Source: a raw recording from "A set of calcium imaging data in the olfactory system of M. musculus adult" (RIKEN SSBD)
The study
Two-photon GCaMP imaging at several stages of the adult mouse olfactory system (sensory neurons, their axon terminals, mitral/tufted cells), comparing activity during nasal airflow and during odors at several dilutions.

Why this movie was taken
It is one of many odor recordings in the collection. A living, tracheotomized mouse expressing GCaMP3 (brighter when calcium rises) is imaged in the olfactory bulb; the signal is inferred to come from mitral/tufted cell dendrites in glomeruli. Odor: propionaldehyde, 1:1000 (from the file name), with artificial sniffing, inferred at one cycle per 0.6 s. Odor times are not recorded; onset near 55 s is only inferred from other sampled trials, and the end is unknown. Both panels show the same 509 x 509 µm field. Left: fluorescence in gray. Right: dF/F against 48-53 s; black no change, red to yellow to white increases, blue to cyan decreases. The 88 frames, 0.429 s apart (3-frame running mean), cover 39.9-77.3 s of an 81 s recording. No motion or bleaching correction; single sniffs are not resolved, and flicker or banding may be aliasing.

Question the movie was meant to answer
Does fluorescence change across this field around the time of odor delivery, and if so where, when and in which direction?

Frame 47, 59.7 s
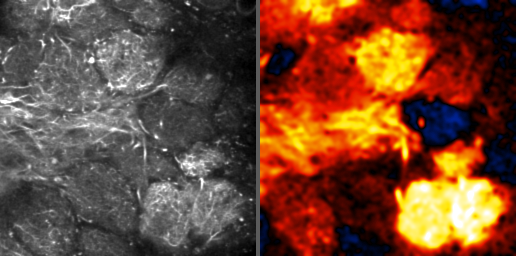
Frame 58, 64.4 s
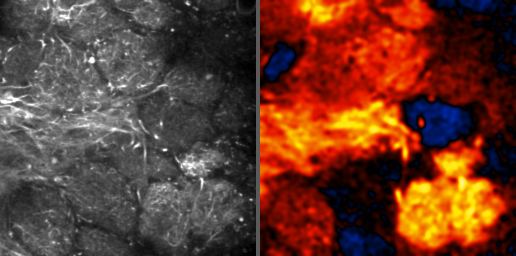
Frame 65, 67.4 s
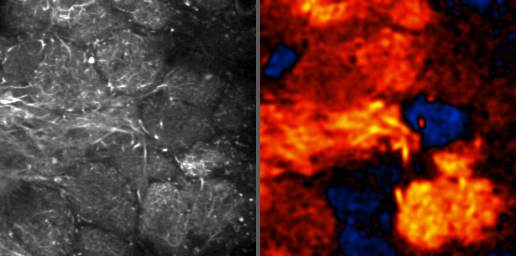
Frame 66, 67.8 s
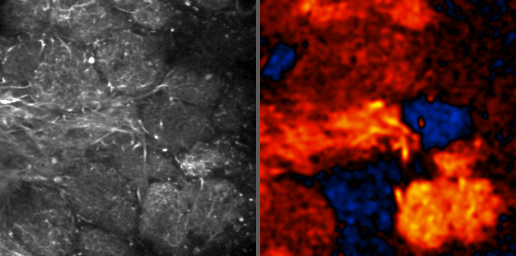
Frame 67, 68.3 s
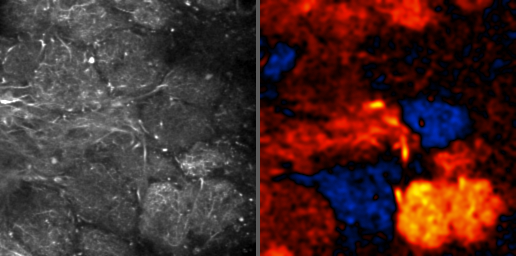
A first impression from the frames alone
Brief excitation flips to suppression that outlasts the main odor response by about ten seconds. Frames: the glomerulus is weakly raised until 56.7 s, below reference by 57.5 s, and stays low to 77.3 s, although most excited glomeruli collapse around 67-69 s. Neither recovery nor rebound is seen. Established knowledge: interglomerular inhibition can suppress mitral/tufted cells, and airflow can drive some sensory neurons. Inference: the late phase cannot simply track total neighbouring excitation. Inhibition from a still-active source such as the lower-right pair, long-lasting inhibition, or lasting loss of airflow-driven resting input are candidates.

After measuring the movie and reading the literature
Glomerulus briefly excited, then dimmed past odor response
In three of three recordings of the same spot in the mouse smell-processing center, the spot lights up for about two seconds, then falls below its resting brightness and is still dim when the recording ends, about nine seconds after strongly responding neighbors have calmed down.

The cause of this dimming was not tested: no sensory-terminal, no-odor, flow or drug recording is available, and recovery lies beyond the clip. What is seen is robust. In 3 of 3 trials of one field, the round glomerulus right of center rises briefly, crosses below rest at 57.5 s and stays low. In the main movie it reaches -0.18 as most neighbors collapse and remains at -0.17 to 77.3 s, without appreciable recovery. In each trial, 17 of 17 late frames are below the lowest of 35 pre-odor frames. In trials 7 and 8, for which I saw the numbers, neighbors half-collapse at 67.8-68.3 s, so the low state lasts at least 9 s longer. Trial 7 is weaker during the odor.

Image shift is at most 0.2 pixel and the lower-left glomerulus and dark corner return near reference. Three-frame averaging and smoothing can shift onset by a fraction of a second but cannot create a multi-second fall; the excerpt could hide recovery. A small focus contribution is not fully excluded.

The simplest reading is lost ongoing activity. Slow fluctuation drops to 0.26 and 0.36 of its usual size in two trials but only to 0.84 in the third. A far-left glomerulus, barely excited, also dims and quiets in 3 of 3 trials. Against a tight link, two glomeruli not clearly suppressed in those trials also quieted. Brighter resting trials fell further, but three points prove little.

The reader's inference that the late phase does not simply track summed neighboring excitation is supported: dimness is greatest after that excitation falls. Part of the late deepening may be stray light disappearing. The lower-right pair is an unconvincing sole source: it falls by roughly half while the target is flat, and the lower-middle glomerulus touching it recovers. A silent target could conceal waning inhibition, so this is not decisive. I favor lasting circuit inhibition over lost sensory or airflow-driven drive, about two to one, by inference.

Suppressed and excited-then-suppressed mitral/tufted glomeruli are known. The nearest paper opened, PMC8059884, shows both; suppressed calcium there rarely accompanied excitatory glutamate. PMC8578712 interprets such dimming as inhibition of ongoing spiking, and PMC6597857 notes that it needs baseline activity to be visible. What remains as new is the long aftermath in one glomerulus, repeated three times. The source paper and its Figure S4 were not readable, so the authors may already show it. I score it as a clean new case of a known kind; sensory-terminal imaging with flow traces until recovery would decide the cause.

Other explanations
1. Inhibition from the still-active lower-right pair (part of the inhibition figure; about 15-20% as main cause). For: pair near +1.0 at 68.5-72 s. Against: pair falls to +0.62 and +0.48 by 73-77 s while the target stays flat; the lower-middle glomerulus bordering the pair recovers (-0.104 to -0.034) while the distant far-left one stays at about -0.12. A silenced target could not report a weakening inhibition, and inhibition need not fall with distance. 2. Loss of sensory or airflow-driven resting input (about 30%). For: loss of resting fluctuation; published airflow-driven activity. Against: the initial burst shows the odor first excites it, although adaptation could follow. 3. Artificial sniffing stopped near 67-68 s (about 10%, late step only). Suppression began at 57.5 s and several glomeruli keep fluctuating. No flow trace. 4. Stray light explains the late step (about 60% for the step); stray light leaving cannot by itself push F below the pre-odor level. 5. Drift, focus, bleaching, reference choice or color scale: under 5%. 6. Three-frame averaging, blur or excerpting: cannot create a multi-second fall; averaging smears onset and crossing by about 0.4 s, and the excerpt does hide recovery. 7. Blood-volume absorption: about 5%; glomerular outline and repeats argue against it, not directly measured.

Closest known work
NEAREST, opened: PMC8059884. Same: glomerular glutamate and calcium signals in mitral/tufted cells include suppressive (54/748) and biphasic (26/748) glutamate responses, and suppressive components in 17% of significant anesthetized calcium responses. Differs: odor presentations of a few seconds, and the passages read give no suppression outlasting neighbors by about 9 s. It also goes against ordinary pairing here: only 2 of 72 suppressive calcium responses (anesthetized) came with excitatory glutamate. LEFT AS NEW: the duration after the neighbors' collapse and the loss of resting fluctuation, in one glomerulus. Others opened: PMC8578712, GCaMP6f suppression read as inhibition of ongoing spiking, persists under GABA-B block, eliminated by glutamate-receptor block; late persistence not in passages read. PMC11908152, awake glomeruli excited or suppressed by concentration, explained by inhibition; amplitudes measured during odor. PMC6597857, detecting suppression depends on baseline activity. PMC13116878, glomerulus-specific resting activity driven by sensory neurons, airflow and cholinergic input. PMC3610170 and PMC8275716, related imaging, no matching late suppression in the passages found. PMC5719977 gave no match for the words searched; PMC4219419 gave only an unrelated passage: neither was read in full. Seen only as citations, not opened: Patterson et al. 2013 (odor afterimage), Economo et al. 2016.

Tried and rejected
Motion, bleaching, saturation, duplicated frames: rejected. Reference choice: using all pre-odor frames reduces the late value only from about -0.17 to -0.157. Neighbor light correction: shrinks the late step, does not remove suppression. Smaller ROI: same late-to-lowest-pre ratio, 0.90-0.91. Focus: fine contrast largely kept in the full ROI, though it fell in the small ROI (0.135 to 0.114), so a slight focus contribution is not fully excluded. Color panel bluer late in the main movie and both others. Target-only dimming: rejected, the far-left glomerulus is below every pre-odor frame in 17 of 17 late frames in 3 of 3 trials, and the top glomerulus in 1 of 3. Quieting specific to suppressed glomeruli: not supported. A correlation of dimming with quieting was computed but its printout was cut off, so it is not used. Single-sniff timing cannot be tested at this scan rate.

